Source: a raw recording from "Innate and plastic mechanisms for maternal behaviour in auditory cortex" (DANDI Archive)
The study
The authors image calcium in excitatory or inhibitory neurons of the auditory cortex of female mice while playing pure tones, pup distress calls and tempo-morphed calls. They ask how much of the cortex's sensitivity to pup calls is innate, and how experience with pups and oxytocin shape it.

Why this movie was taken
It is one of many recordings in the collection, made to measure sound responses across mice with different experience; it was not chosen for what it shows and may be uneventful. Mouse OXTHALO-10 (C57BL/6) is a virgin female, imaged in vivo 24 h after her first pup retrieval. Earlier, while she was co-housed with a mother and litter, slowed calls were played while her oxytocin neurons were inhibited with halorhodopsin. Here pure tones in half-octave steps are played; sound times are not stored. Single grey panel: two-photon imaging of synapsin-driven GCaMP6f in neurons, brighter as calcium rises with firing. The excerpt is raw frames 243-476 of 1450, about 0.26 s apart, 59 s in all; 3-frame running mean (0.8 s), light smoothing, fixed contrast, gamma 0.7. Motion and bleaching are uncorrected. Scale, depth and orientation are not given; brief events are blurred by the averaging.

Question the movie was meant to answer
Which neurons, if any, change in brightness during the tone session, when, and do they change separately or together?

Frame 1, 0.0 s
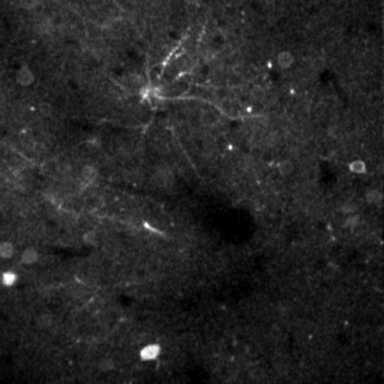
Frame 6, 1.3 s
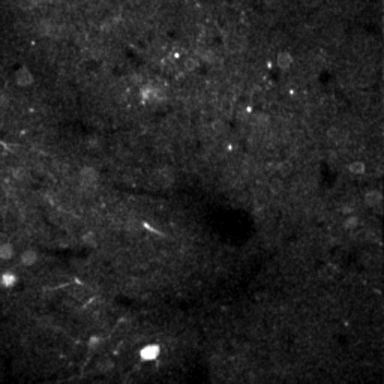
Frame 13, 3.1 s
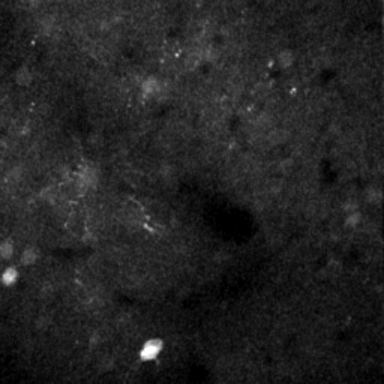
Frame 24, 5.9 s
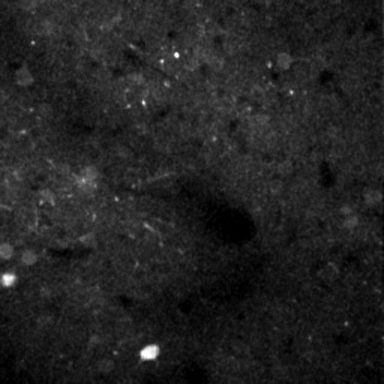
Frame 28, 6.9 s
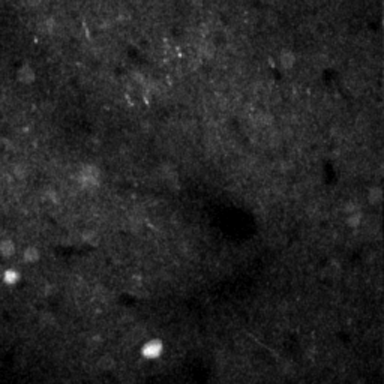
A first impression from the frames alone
The two brightest neurons may fire at different fixed phases of a hidden cycle of about 5 s. The notes call the two cells uncorrelated, but the spacing of their onsets suggests a shared clock. The lower soma rises near 20.5, 30.7 and 45.8 s, gaps of 10.2 and 15.1 s, close to two and three units of 5.1 s. The left soma rises near 3.1, 12.3, 32.3, 38 and 47.8 s, gaps of 9.2, 20.0, 5.7 and 9.8 s, roughly two, four, one and two units. On a 5.1 s cycle the lower soma falls near phase 0, and four of five left-soma onsets fall about 1.7 to 2.3 s later. Left-centre branches (about 15.4, 26.1 s) and several radiating-neuron events (about 40.7, 45.8, 50.7 s) also lie near phase 0. The earlier note that the diffuse glow recurs about every 5 s fits. Inference: if tones are evenly spaced, each cell could answer only some of them, one near onset and one late or at rebound. The period was chosen after seeing the data and events are few. The 43.8 s branch event and the 27.1 s punctum do not fit, and the 3.1 s onset fits poorly.

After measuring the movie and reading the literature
Hidden five-second beat, but only one cell follows
The background glow of a mouse's auditory cortex pulses about every 5.1 seconds during this tone session, probably with the unrecorded tones, and one very bright neuron's three clear rises all fall just after such pulses, but the claim that a second neuron fires at its own fixed moment does not hold up.

Three tests the claim needs could not be run: alignment to a tone log, the other 1216 raw frames, and silent recordings. Two that were run came out against it: the left soma and the surrounding processes are not significantly locked to the beat.

The beat itself is real in this movie. Neuropil brightness, with frame movement regressed out, has its strongest period at 20 frames, 5.12 s, beyond every surrogate, while movement has no such rhythm. Peaks align in 10 of 11 cycles. With the motion episode cut and no regression, 4 of 4 quadrants carry it and the dark vessel does not, so averaging, flicker or drift are unlikely sources.

Its cause is inferred. Counted in raw frames, the other three tone movies pooled support a shared phase (p = 0.012), and the two call movies do not (p = 0.99). But only 1 of 3 is significant alone, the other two together give p = 0.11, and phase differs by about 1 s between mice. A tone every 20 frames is the simplest reading; the source paper could not be read.

The lower soma fits, on few events. Its 3 of 3 large motion-free rises start at phases 3, 3 and 2, about when the neuropil peaks, in only 3 of about 11 cycles. With the period set by the neuropil, p = 0.009-0.017; from the cell alone, 0.08; with three motion-affected rises included, 0.10. Sparse answers to repeated tones are ordinary. In the call movie the same cell's three large rises are 41 frames apart, so a rhythm of its own is possible, although the 60-frame gap here argues against it.

The left soma does not pass. Five onsets spread over phases 10-17, p = 0.07 at the fixed period and 0.81 with scanning. The reader's 47.8 s onset is a slow rise during movement. The cell sits on the frame edge, and in the call movie its rises correlate with frame movement (r = 0.45); here that link is not significant. Auditory cortical cells can follow locomotion, so movement is at least as good an account as a late response.

The secondary evidence fails. A detector that finds the visible branch events gives 49 onsets in 14 regions with no clustering on the cycle (p = 0.25; merged in time 0.90).

So brightness changes are largely separate, over a weak shared pulse that is probably tone-evoked. Cell-specific response timing is already known; what remains is a possible way to recover this recording's lost tone schedule.

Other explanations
1) Left-soma rises follow brain movement/arousal or its moving in and out of focus at the frame edge. For: in the call movie its rises correlate with frame speed (r = 0.45 at lag 0, shift test p below 0.01; event test p = 0.039). Against: not significant in the main movie (r = 0.31, p = 0.21; event test p = 0.19). About 45%; spontaneous or unlocked sound-driven firing takes most of the rest.
2) The lower soma has its own rhythm of about 10 s. For: in the call movie three large onsets come 41 frames (10.5 s) apart twice running (the first during motion), and the call-movie neuropil shows no 41- or 20.5-frame cycle (p = 0.38-0.45), so a matching call schedule is not evident. Against: a 60-frame gap in the main movie and agreement with an independent clock there. About 25%.
3) The neuropil pulse is a motion/focus artefact. For: raw neuropil correlates with displacement (r = 0.59). Against: removing motion strengthens it, speed lacks it, the vessel lacks it. About 5%; axial movement evoked by sound is not excluded.
4) Chance fit with the period chosen afterwards. Soma data alone cannot exclude it (scanned p = 0.08 lower, 0.81 left); the neuropil, found without the somata, does for the clock but only partly for three soma events.
5) Left soma as a late, offset or rebound response: mean start is about 10 frames (2.6 s) after the lower soma's, as the reader said, but not significantly concentrated. About 12%.
6) Processing. A 3-frame running mean, fixed contrast and gamma cannot create a 20-frame cycle; they blur onsets by about one frame. The excerpt limits the soma to three events and cuts one onset. Clipping distorts amplitude more than onset time. Field-wide laser or detector flicker would give a common pulse, but the vessel does not show it and the call movies lack it.

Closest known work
Nearest opened: PMC8057817 (passages), two-photon mouse auditory cortex neurons with distinct ON and OFF responses, some stimulus-selective. Same: cells differ in response timing. Differs: logged sounds, 20 repeats, 2343 neurons. What is left as new is only that an unrecorded 20-frame pulse can be read from the neuropil of this recording. PMC12685297 (opened by passages): variable trial-by-trial tone responses, tones every 5.8-6.5 s; fits a cell that answers only some tones. PMC10499203 (opened by passages): auditory cortex ensembles encode locomotion speed beside sound; nearest to the left-soma movement rival, with locomotion measured. PMC5767681 (opened by passages): tone responses of variable time course and reliability, neuropil subtracted. PMC8387235 (opened by passages): tones at 0.5-1 Hz for electrode mapping; not this schedule. PMC13725235 (not opened; abstract opening): offset responses along the auditory pathway.

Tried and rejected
Space-time event detector with motion mask: masked 37-58% of frames; Rayleigh p = 0.005 in main and 0.002 in rec_15981217, but about 30-38% of other periods did as well or better. Onset-rate measure with global change subtracted: p below 0.002 in main, but the subtraction can imprint the neuropil cycle. Autocorrelation of raw neuropil at 5 s only 0.06 in main, dominated by the 9 s motion episode. First ROI detector missed visible branch events and was replaced. Circular-shift fold of positive derivative, motion epoch excluded: 2% of scanned periods do as well as 20 for the lower soma, 6% for the left. Test of 20.5- and 41-frame cycles in call movies: none. Two scripts failed and were rerun (checks and, in part, 22). All 1450 frames, as the reader asked for, are not available.

